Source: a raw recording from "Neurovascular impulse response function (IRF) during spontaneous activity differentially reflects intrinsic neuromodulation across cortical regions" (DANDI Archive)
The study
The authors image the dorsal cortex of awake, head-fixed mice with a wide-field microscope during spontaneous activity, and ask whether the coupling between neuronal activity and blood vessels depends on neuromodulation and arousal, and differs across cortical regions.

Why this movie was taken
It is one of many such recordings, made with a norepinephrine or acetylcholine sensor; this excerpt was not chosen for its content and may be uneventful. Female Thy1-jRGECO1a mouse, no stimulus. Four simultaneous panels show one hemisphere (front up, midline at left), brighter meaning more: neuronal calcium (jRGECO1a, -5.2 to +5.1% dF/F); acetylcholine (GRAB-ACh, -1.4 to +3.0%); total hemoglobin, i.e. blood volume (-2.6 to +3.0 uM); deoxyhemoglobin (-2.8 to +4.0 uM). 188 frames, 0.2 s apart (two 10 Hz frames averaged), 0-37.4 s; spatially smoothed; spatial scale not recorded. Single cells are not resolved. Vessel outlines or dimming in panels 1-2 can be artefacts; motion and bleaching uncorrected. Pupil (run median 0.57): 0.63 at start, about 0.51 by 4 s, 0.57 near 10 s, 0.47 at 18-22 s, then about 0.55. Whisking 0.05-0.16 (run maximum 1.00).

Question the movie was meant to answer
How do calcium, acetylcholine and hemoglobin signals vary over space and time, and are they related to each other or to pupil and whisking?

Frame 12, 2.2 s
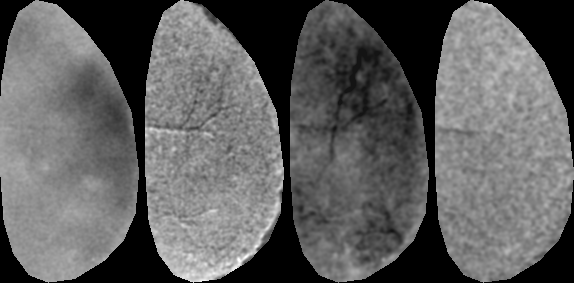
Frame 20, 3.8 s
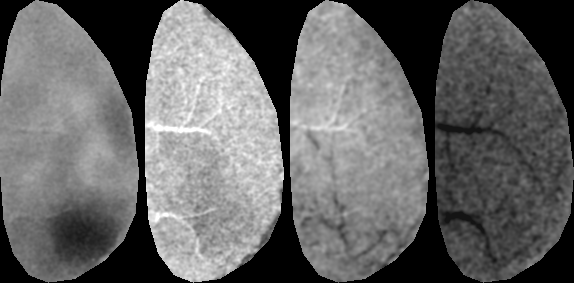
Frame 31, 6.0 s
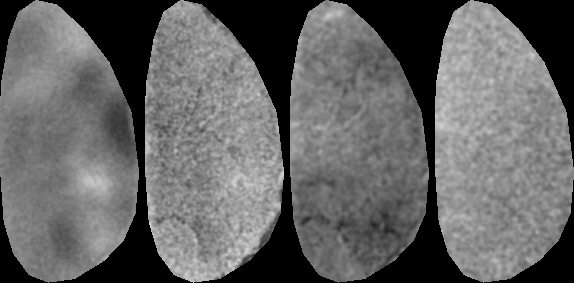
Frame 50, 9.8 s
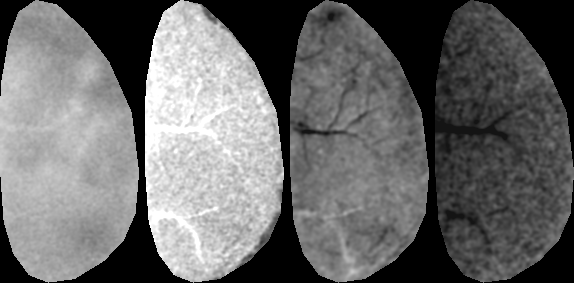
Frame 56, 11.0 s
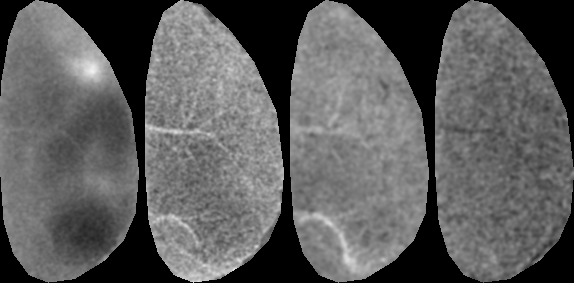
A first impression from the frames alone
Emptied segment of an artery-like vessel repeatedly appears in front first and farther back later. Seen: this vessel empties in four episodes (about 2.2-3.8, 13.8-14.8, 18.8-20.2 and 33.4-35.2 s) with no clear deoxyhemoglobin counterpart, and is faintly full at 32.0 s. The stills suggest a consistent order. At 3.2, 13.8 and 19.2 s the emptied part includes the frontal stretch, while at 3.8, 14.8, 20.2 and 35.2 s mainly a fainter posterior stretch remains. Surrounding cortex is often filling or full at the time, so this vessel does not simply follow the shared swing. Inference: a constriction may be conducted along a pial artery, or its front may reopen first. The notes report emptying in some of these episodes but not this order. The late segments are faint, so confidence is moderate to low.

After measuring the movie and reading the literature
Emptying travels front-to-back along a brain surface vessel
In one resting awake mouse, a long artery-like vessel on the brain surface repeatedly lost blood at its front and then, about one second later, at its back: in two recordings all 9 emptyings that could be matched at both ends ran this way, while 5 others seen at the front had no match at the back, and travel of this kind along brain arteries is already known.

What could not be tested comes first: vessel diameter, flow direction, vessel identity and any intervention on the vessel wall. The order of emptying is seen; its cause is inferred.

A long vessel runs from frontal cortex backwards, crossing the transverse vein. The first reader saw its emptied stretch in front first and farther back later. In the four episodes named, that is correct, 4 of 4: the back lags by 0.87-1.75 s. Over the whole clip the lag is 0.89 s, against 0.04 s in tissue alongside. It is 0.92 s after removing fitted image displacement and 0.85-0.97 s when any one episode is left out. No phase-randomised surrogate reached the observed correlation. The dip is a single trough without a paired bright edge. Averaging two frames and smoothing cannot make a lag of four to five frames that the flanks lack.

The rule has exceptions. Two of six front troughs in this clip have no match at the back, and outside the four episodes there is no travel. The lag grows in steps rather than smoothly, and is earliest a little behind the front tip.

The same vessel in another run of this mouse gives 1.01 s, with 5 of 8 front troughs matched, all later at the back; two of seven back troughs had no earlier front trough. Together, 9 of 14 front troughs were matched, and 9 of 9 ran front to back. None of five vessels I picked in other mice showed a clear lag, a weak test because paths were short and events few. The result therefore rests on one vessel in one mouse.

The vessel is probably an artery: when total hemoglobin falls by 0.5-0.65 uM, deoxyhemoglobin does not fall. Change in wall tone conducted along it is my best explanation (about 75%). Separate local responses with graded latency remain possible; calcium was only weakly related here but reached r 0.39 in the other run. I cannot say whether the wave runs with or against flow. The reader's alternative, a front that reopens first, is seen as a later refilling edge in the main clip, but the second run does not support slower refilling.

Such travel is known. The nearest paper opened reports spontaneous waves along rat surface arteries, with a mean lag of 0.95 s and 4.1 mm/s in one animal. Here the speed would be about 3-4.5 mm/s if a pixel is 20-30 um, which is assumed. A paper whose title states propagation of spontaneous vasomotion along pial arterioles in awake mice could not be opened, nor could the source paper be found. What is left as new is small: a repeated direction of discrete emptyings in one vessel.

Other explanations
1. Each stretch has its own local drive and latency, without conduction: about 16%. For: stepped lags, unmatched front troughs; calcium correlates up to 0.39 with the front in the other run. Against: flank HbT synchronous; calcium r at most 0.21 in the main clip. Needs intervention; not run.
2. Haematocrit or volume change carried by flow, or a vein: about 6%. For: flow also moves at mm/s; flow unmeasured. Against: no HbR fall; vessel not evident in the HbR vein map.
3. Image displacement: about 2%. Against: single trough, inconsistent displacement sign, lag unchanged after displacement regression.
4. Flank subtraction, smoothing, averaging or excerpting: about 1%. Two-frame averaging (0.2 s) and 1.5 px smoothing apply equally to all pixels and cannot make a lag of four to five frames that is absent in the flanks. Excerpting (37 s from the pupil-variable half of the run) cannot make the order but limits any claim on how often it occurs.

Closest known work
Nearest opened: PMC12715225 (passages). Same: spontaneous HbT wave along a surface artery, proximal end leading by 0.95 s on average, 4.1 mm/s in one animal. Differs: anaesthetised rat, averages around peaks of rhythmic vasomotion. It also describes animals in which all branches rise together.
PMC12337775 (opened, passages): awake mouse, wide-field HbT along artery centrelines, 4.13 mm/s, slowed by loss of endothelial connexins. Differs: evoked dilation.
PMC7481125 (opened, passages): awake mouse, evoked retrograde dilation, 1.15 mm/s (OCT), about 1.6 mm/s (HbT).
PMC12361817 (opened, passages): awake mouse; states that about one-third of cortical arterioles show propagating vasomotion at rest, at hundreds of um/s, neighbours sometimes in opposite directions.
PMC10581232 (Munting 2023, 'Spontaneous vasomotion propagates along pial arterioles in the awake mouse brain like stimulus-evoked vascular reactivity'): not available; title only, probably the closest of all.
PMC11257831 (Broggini 2024, 'Long-wavelength traveling waves of vasomotion modulate the perfusion of cortex'): not available; title only.
Left as new: at most, a repeated direction of discrete emptyings in one vessel of one mouse.

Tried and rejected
Rejected as explanations: image displacement, frame-wide flicker and synchronous tissue swing. A vein is unlikely, though the HbR panel is noisy: vessel HbR sd 0.11-0.24 uM against 0.10-0.12 on dummy lines. In segment B, beside the transverse vein, HbR contrast is as large as in a thin vein (0.24 against 0.21), so B does not help to identify an artery.
Calcium as a position-by-position driver: weak in the main clip, not excluded.
Claims dropped or narrowed: 'eight of nine troughs' in the second run (biased window); lag rising 'steadily' (it is stepped); refilling slower than emptying. In the main clip the refilling edge reaches the back at 1.4 s and emptying at 0.6 s (r 0.60, 0.70), but in the second run refilling at the back gave -2.4 s (r 0.48), a contrary and unreliable value.
Not found: repeat in other mice; travel outside episodes.

